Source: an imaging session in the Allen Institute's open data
# The odd picture out: one photograph splits the inhibitory cells of mouse visual cortex

A mouse watched eight photographs for an hour while 575 inhibitory neurons in its primary visual cortex were recorded. Nearly half of these cells were most active during the same photograph, number 62 in the set. That looks like a shared favourite. But when the flashes ended and no picture was shown at all, largely the same cells rose again, and the minority that picture 62 had quietened fell again.

This suggests the reverse reading: seven of the pictures may hold down about half of the local inhibitory cells, and the eighth may let them go. The split itself is firm. The explanation is a hypothesis, resting on two brief views of an empty screen.

## The circuit and the experiment

Cortical inhibitory neurons restrain the excitatory cells around them, and they also restrain each other. From other work, parvalbumin cells supply fast inhibition near the cell body. Somatostatin cells inhibit dendrites and many other interneurons. VIP cells mainly inhibit somatostatin cells. Neurogliaform cells, common near the surface, spread a slower inhibition.

In this five-month-old male, inhibitory neurons of all classes carried the calcium indicator jGCaMP8s, so the class of any one cell is unknown. The cells lay in eight planes, 45 to 338 µm deep, beneath one patch 400 µm across. That spans layer 1 to roughly the top of layer 4. Each plane was imaged 9.5 times a second. Activity is given as a calcium signal, the percentage by which a cell's fluorescence exceeds its baseline.

The mouse was at the first training stage that uses photographs. One picture flashed for 250 ms every 750 ms, with grey in between, for a run of at least ten flashes. Then the picture changed, and a prompt lick earned water. There were 264 changes, 15 of them with free water, and no flashes were omitted.

For 36 minutes the mouse worked, catching 81 of 112 changes (72%), although it also licked at 17% of unchanged flashes. Then it largely quit, catching 9 of 137, and its mean running speed tripled from 5 to 16 cm/s.

The basic visual response was ordinary. Calcium began to rise within 100 ms of a flash and peaked at 300 ms. Repeated flashes excited 85% of cells and produced a dip in 7%. Almost every cell (569 of 575) distinguished among the pictures.

## One picture splits the population

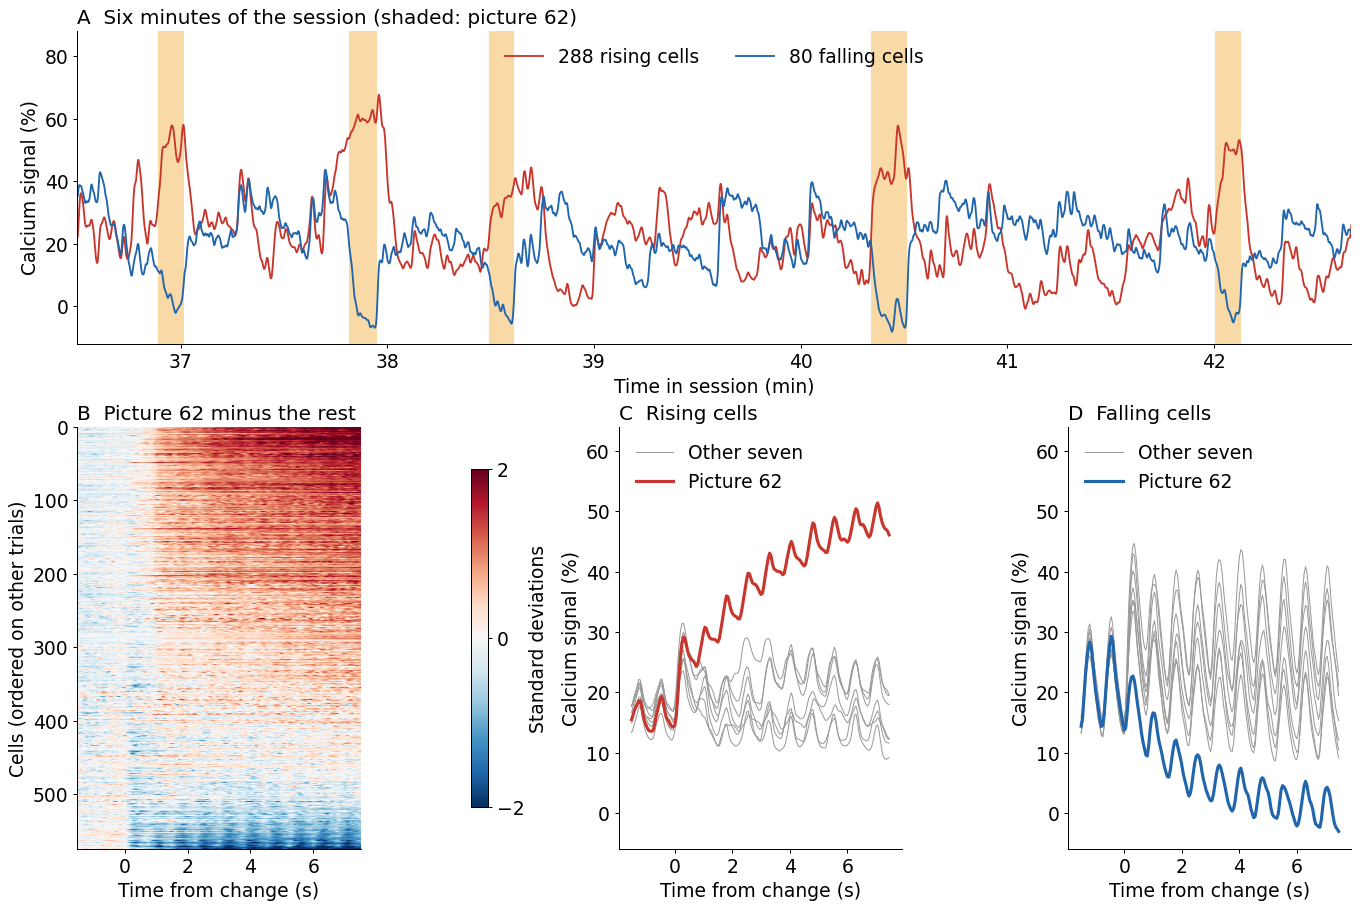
By the seventh to tenth flash of a run, picture 62 was the most effective picture for 274 cells, or 48%. No other picture claimed more than 11%. Calcium grew over the run in 302 cells under picture 62, against 6 to 41 cells under each of the others.

In 288 cells, called rising cells here, calcium both grew during picture 62 and ended above its average for the other pictures. Their signal reached 47%, against 19% otherwise. Another 80, the falling cells, ended below that average, at 1% against 23%. For half of them it was the weakest picture. The two groups were intermingled across the patch. Rising cells made up 54% of the cells down to 246 µm, but only 29% at 338 µm. Falling cells were commonest in the two deepest planes, at about 21%.

The split was dependable. The rising group rose in 33 of the 34 runs of picture 62, and the falling group fell in all 34. Groups chosen from half of the runs separated picture 62 perfectly from the rest in the other half. With picture labels shuffled, no cell qualified as rising.

The split appeared both while the mouse worked and after it quit. It was just as large in unrewarded runs, where speed was 16 cm/s under picture 62 and under the rest. Glow from the surrounding mesh of axons and dendrites, the neuropil, does not explain it either. The neuropil brightened by about 5% around both groups, yet rising cells brightened by 14% before any correction, and 58 of the 80 falling cells dimmed.

## An empty screen partly mimics picture 62

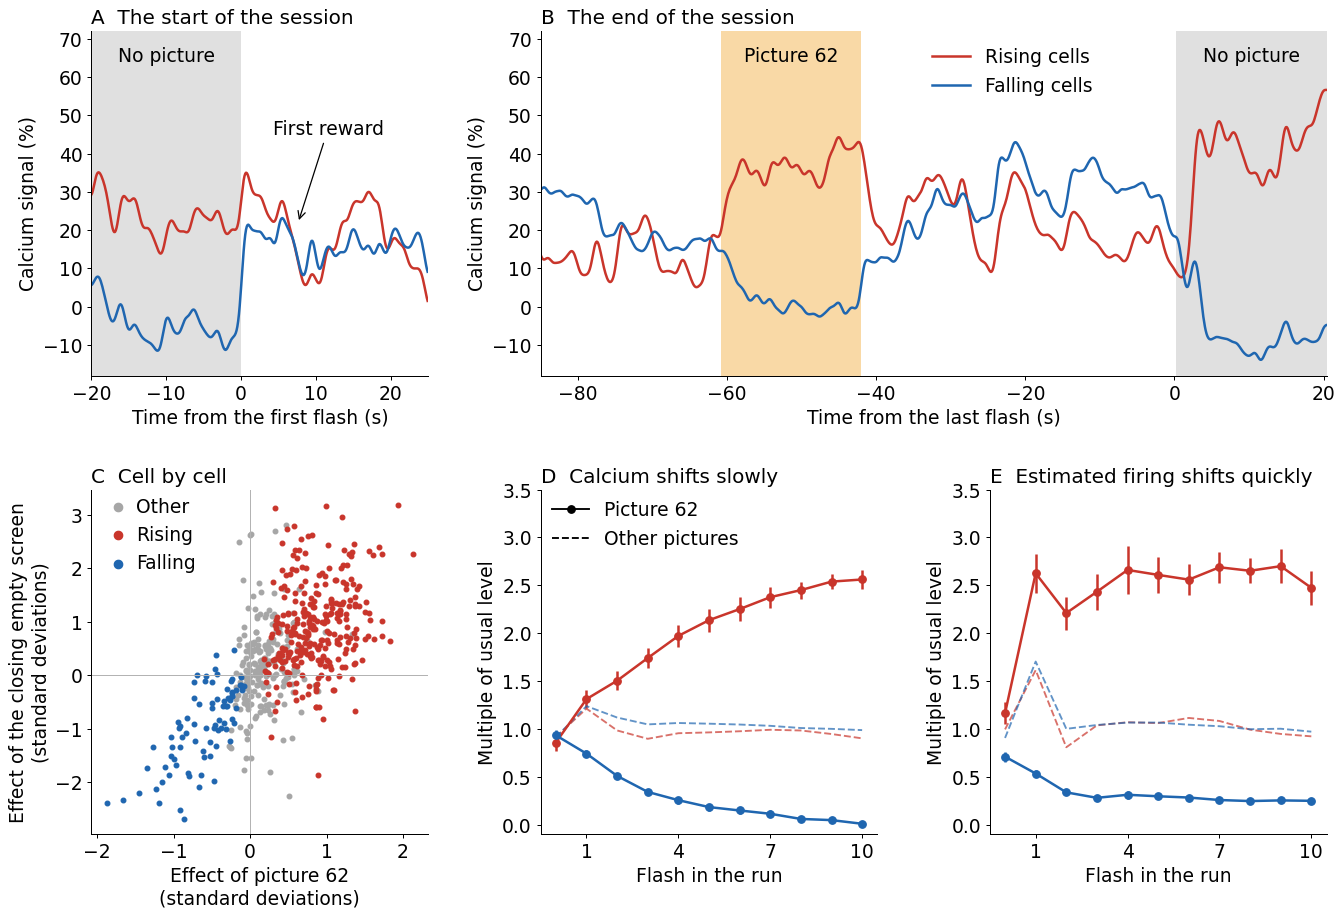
The recording ran for 20 seconds before the first flash and 20 seconds after the last, presumably with a plain grey screen. Falling cells lay below their baseline in both periods (panels A and B). After the last flash, rising cells climbed to 43%, from 20% under the preceding pictures.

Across all cells, the effect of this closing period correlated at 0.62 with the effect of picture 62 (panel C), though at only 0.2 among the rising cells. The opening period gave 0.54 overall. No other picture matched either period better than 0.25. None of 156 similar stretches of viewing the other pictures resembled picture 62 by more than 0.38.

The likeness has limits. The closing rise came abruptly, 2 seconds after the last flash, as the mouse sped up, so arousal may have contributed. In the opening period rising cells stood at only 22%, or about 45% if measured against the baseline of later minutes. On either measure, the first ten flashes switched the falling cells on without lowering the rising cells. Nor was picture 62 invisible. It evoked a population flash response of ordinary size, and the working mouse caught 9 of 16 changes to it.

Picture 62 did drive the falling cells unusually weakly. These normally gave about three times the flash response of the rising cells. Their response to the first flash of picture 62 was 7%, against 21% for the first flash of other pictures.

Other work suggests a mechanism. In mouse visual cortex, somatostatin cells respond to high contrast, whereas VIP cells prefer low contrast and are suppressed by high contrast. The two classes inhibit each other (Millman and colleagues, eLife, 2020). My guess is that picture 62 offers little suitable contrast in the part of the visual field served by this patch. Somatostatin-like falling cells would then lose their drive and release their targets.

Half of all inhibitory cells is probably too many to be VIP cells alone, so the release would have to reach other classes. And among the other seven pictures, those that drove the falling cells harder did not hold the rising cells lower. Extra excitation by picture 62 therefore remains possible. The pictures themselves were not available to test either idea.

## The state bridges the gaps, but its slow growth may be only calcium

The rising cells' calcium climbed with a time constant of about 3 seconds, with a plausible range of 2 to 6 (panel D above). It is tempting to see a circuit that counts repetitions, but calcium may simply be accumulating.

Firing estimated from the calcium, allowing for its slow decay, jumped to about 2.5 times its usual level on the first flash and stayed there through the tenth (panel E). Other pictures gave a brief jump to 1.6 times. Estimated firing in the falling cells sank to about 30% of its usual level by the third flash. Calcium also drained slowly, with a time constant of about 2 seconds, both in falling cells when picture 62 began and in rising cells when it ended. A quick step in firing, seen through slowly clearing calcium, would produce most of the climb. But the decay is estimated from the same signals. If calcium really clears in half a second, firing itself must build over several flashes.

The extra activity was not confined to the flashes. Late in the grey gaps, when the screen was identical for all pictures, the rising cells' estimated firing was still 2.5 times higher during runs of picture 62. Their flash-locked calcium bump barely changed, at 5% against 4%. Each picture thus seems to set a background level that outlasts it by at least half a second. Slow synaptic inhibition left behind by each effective flash is one possible cause.

## A small group opposes the crowd even without picture 62

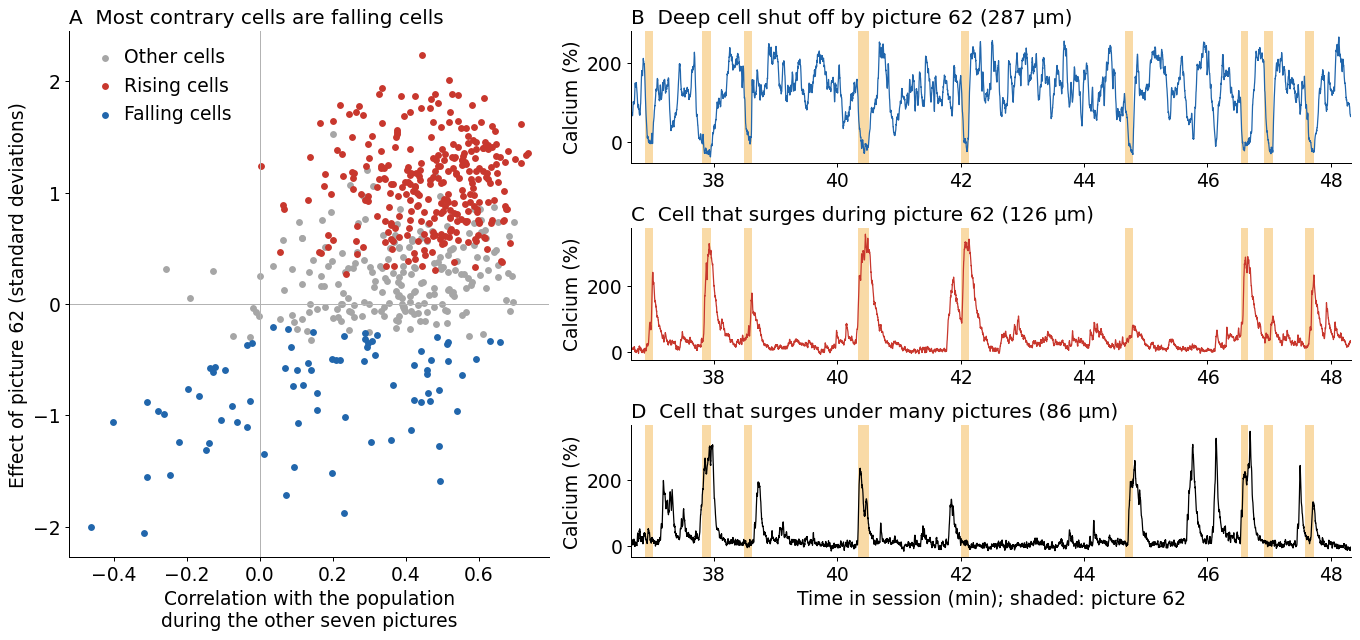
The cells also fluctuated together for reasons that pictures, running and licking did not explain. The average pair correlated at 0.15. A single shared swell, fading over about 4 seconds, carried 20% of this leftover variation. It covered the whole patch: within a plane, correlations fell only from 0.19 between near neighbours to 0.15 beyond 250 µm.

During the other seven pictures, 533 cells followed this swell and 24 moved reliably against it (panel A). Twenty of those 24 contrary cells were falling cells, and none was a rising cell. Their flash responses were three times those of the typical cell. As a group they opposed the rising cells under each of the seven pictures, with correlations from −0.35 to −0.63. The habit was stable: all 16 clearly contrary cells from the first half hour remained contrary in the second.

At the other pole were two tight shallow ensembles of 48 and 40 cells, each centred near 86 µm. Identified in the first half hour, their members still correlated at about 0.5 in the second, against about 0.2 with outsiders. Of these 88 cells, 67 were rising cells and none was a falling cell.

Picture 62 may therefore tip a see-saw that also rocks by itself, as mutual inhibition would predict. Two results restrain this reading. Most falling cells follow the common swell, and the two full groups correlate positively, at 0.41, once pictures and behaviour are accounted for. The number of contrary cells also depends on the neuropil correction: 19 of the 24 stay negative with a milder correction, and 6 with none. The true opponents are a small core. Unmeasured shifts of gaze or arousal could be what rocks them.

## A few cells behave almost like switches

The most contrary cell of all lay at 287 µm (panel B). It held a signal of 100 to 185% under each of seven pictures and dropped to 2% under picture 62. It was equally quiet in both empty periods. Its opposition to the population survived without any neuropil correction.

Seven other cells stood out for being quiet most of the time and then surging. All lay at 126 µm or shallower, and they formed the extreme end of a continuum. Their 160 large, sustained surges had a median length of 10 seconds and a median peak near 250%. The longest lasted 70 seconds. The surrounding neuropil brightened far less.

One of them began 19 of its 23 surges during picture 62, which occupied only 11% of the session (panel C). It typically reached surge level about 5 seconds into a run, and it was also high in both empty periods. Another surged 33 times under seven different pictures, yet ignored many runs of picture 62 (panel D).

Neurogliaform cells can fire persistently after prolonged artificial stimulation, including in anaesthetised mice (Suzuki and colleagues, Frontiers in Cellular Neuroscience, 2014). That is a candidate explanation. However, several of these cells tended to surge together, which points to shared input crossing a high threshold. The indicator's nonlinearity may also exaggerate their all-or-none look.

## A change doubles the flash response, even after the mouse quits

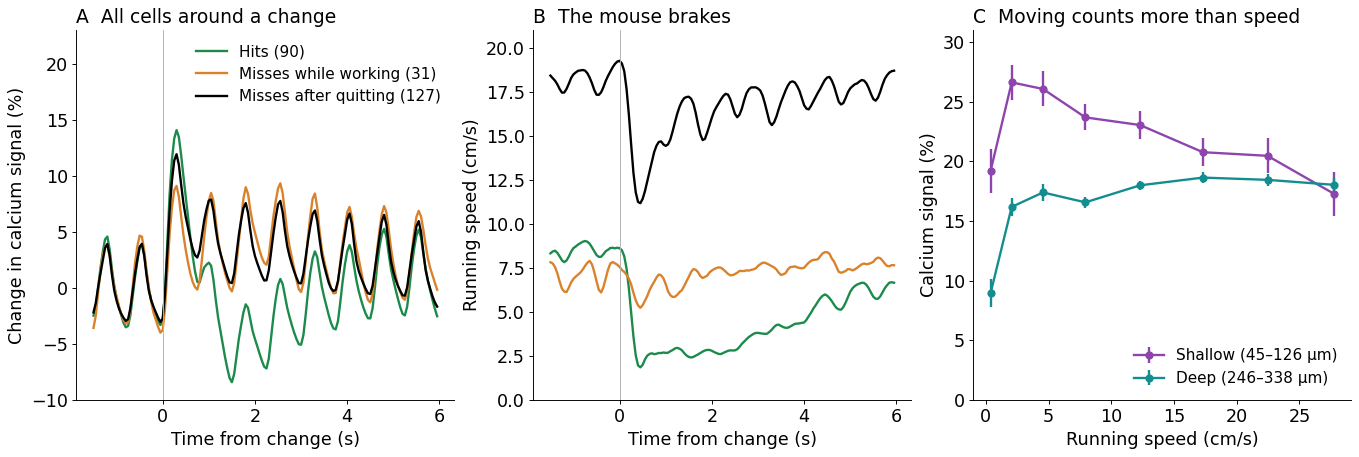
The first flash of a new picture raised the average cell's signal by 14.4 percentage points. Later flashes of the same picture raised it by 6.7. The first flash was reliably stronger in 469 cells (82%) and weaker in 3, and the boost was essentially gone by the second flash. It was threefold at 45 µm and under twofold in the deepest two planes, mainly because shallow cells responded less to repeats. This gradient was weaker in estimated firing. Rapid, picture-specific adaptation of the excitatory input is the simplest explanation.

While the mouse worked, caught changes (hits) evoked more than missed ones: 15.9 against 13.3 points, after allowing for which picture appeared. The difference was present by 250 ms, ahead of the typical lick at 470 ms. The mouse was already slowing by then, so the difference need not be purely sensory.

Quitting left the doubling intact, at 13.8 points against 6.2. The mouse, too, was still noticing. At changes it no longer answered, it braked from 18 to 12 cm/s (panel B). It tended to brake most for the pictures it had earlier caught best, with a rank correlation of 0.7 to 0.9 across the eight, depending on the moment measured. Braking was not needed for the doubling, which persisted on 22 changes with nearly steady speed. What lapsed was probably the wish to drink, while detection carried on.

## Earned water is followed by a broad dip

Between 1 and 2.5 seconds after a caught change, 461 cells (80%) were less active than after a miss, and only 7 were more active. The population sat 8.6 points lower and recovered by about 5 seconds (panel A). Within the working period alone, about 60% of cells dipped. VIP cells across the cortex are known to be excited by reward in an auditory task (Szadai and colleagues, eLife, 2022). Here at most 30 cells showed an earlier, brief excess, and the dip dominated.

The dip need not be a reward signal. The mouse slowed to about 3 cm/s to drink, and these cells are less active during pauses. Yet allowing for the slowing still left 7 points of the dip. Ten free rewards after quitting brought no clear dip, but they were half the size and were drunk about a second later. Timed from the first lick at these, activity fell by an inconclusive 5 ± 3 points. A brief fall in arousal during drinking is one guess. Licking, stopping and reward overlap too much here to be separated.

## Moving matters more than speed

The mouse was still for only about 5% of the task, nearly all before it quit. Away from rewards, slow walking raised the mean signal from 14% to 21%. It reliably lifted 346 cells (60%) and lowered just 2. Running faster than 20 cm/s added nothing, leaving the mean at 18%.

Individual cells differed by depth (panel C). Shallow cells peaked at a slow walk and declined with speed, while deep cells held their level. Fast running came late in the session, so drift or quitting could mimic this. Yet the depth difference also held for moment-to-moment speed changes within the late period. At 45 µm, 34 of 73 cells declined as speed rose and one increased. At 287 µm, 30 of 92 increased and 10 declined, but the other two deep planes were about evenly split.

Running is known to recruit several inhibitory classes during visual stimulation (Pakan and colleagues, eLife, 2016). The step at the start of movement would fit an arousal input that saturates early, and the depth difference may reflect the changing mix of classes. Even so, running was a minor influence in this nearly always moving mouse. In the median cell it uniquely predicted 2% of the flash-to-flash variation on held-out data, whereas picture identity predicted 22%.

## What this session suggests

This is one patch in one mouse on one day, without eye tracking, cell-class labels or a record of the excitatory cells. It shows that one picture can shift a large group of inhibitory cells and a small, strongly visual one in opposite directions for many seconds. That the small group directly inhibits the large one remains a hypothesis.

The training stage may matter. In this task, VIP cells are driven by novel pictures, but are suppressed by each flash of a familiar one and ramp up between flashes (Garrett and colleagues, eLife, 2020). Here few cells dipped at each flash, yet half may have been held down over whole runs. Whether such suppression later sharpens into the flash-by-flash pattern is a question for following the same cells through learning.

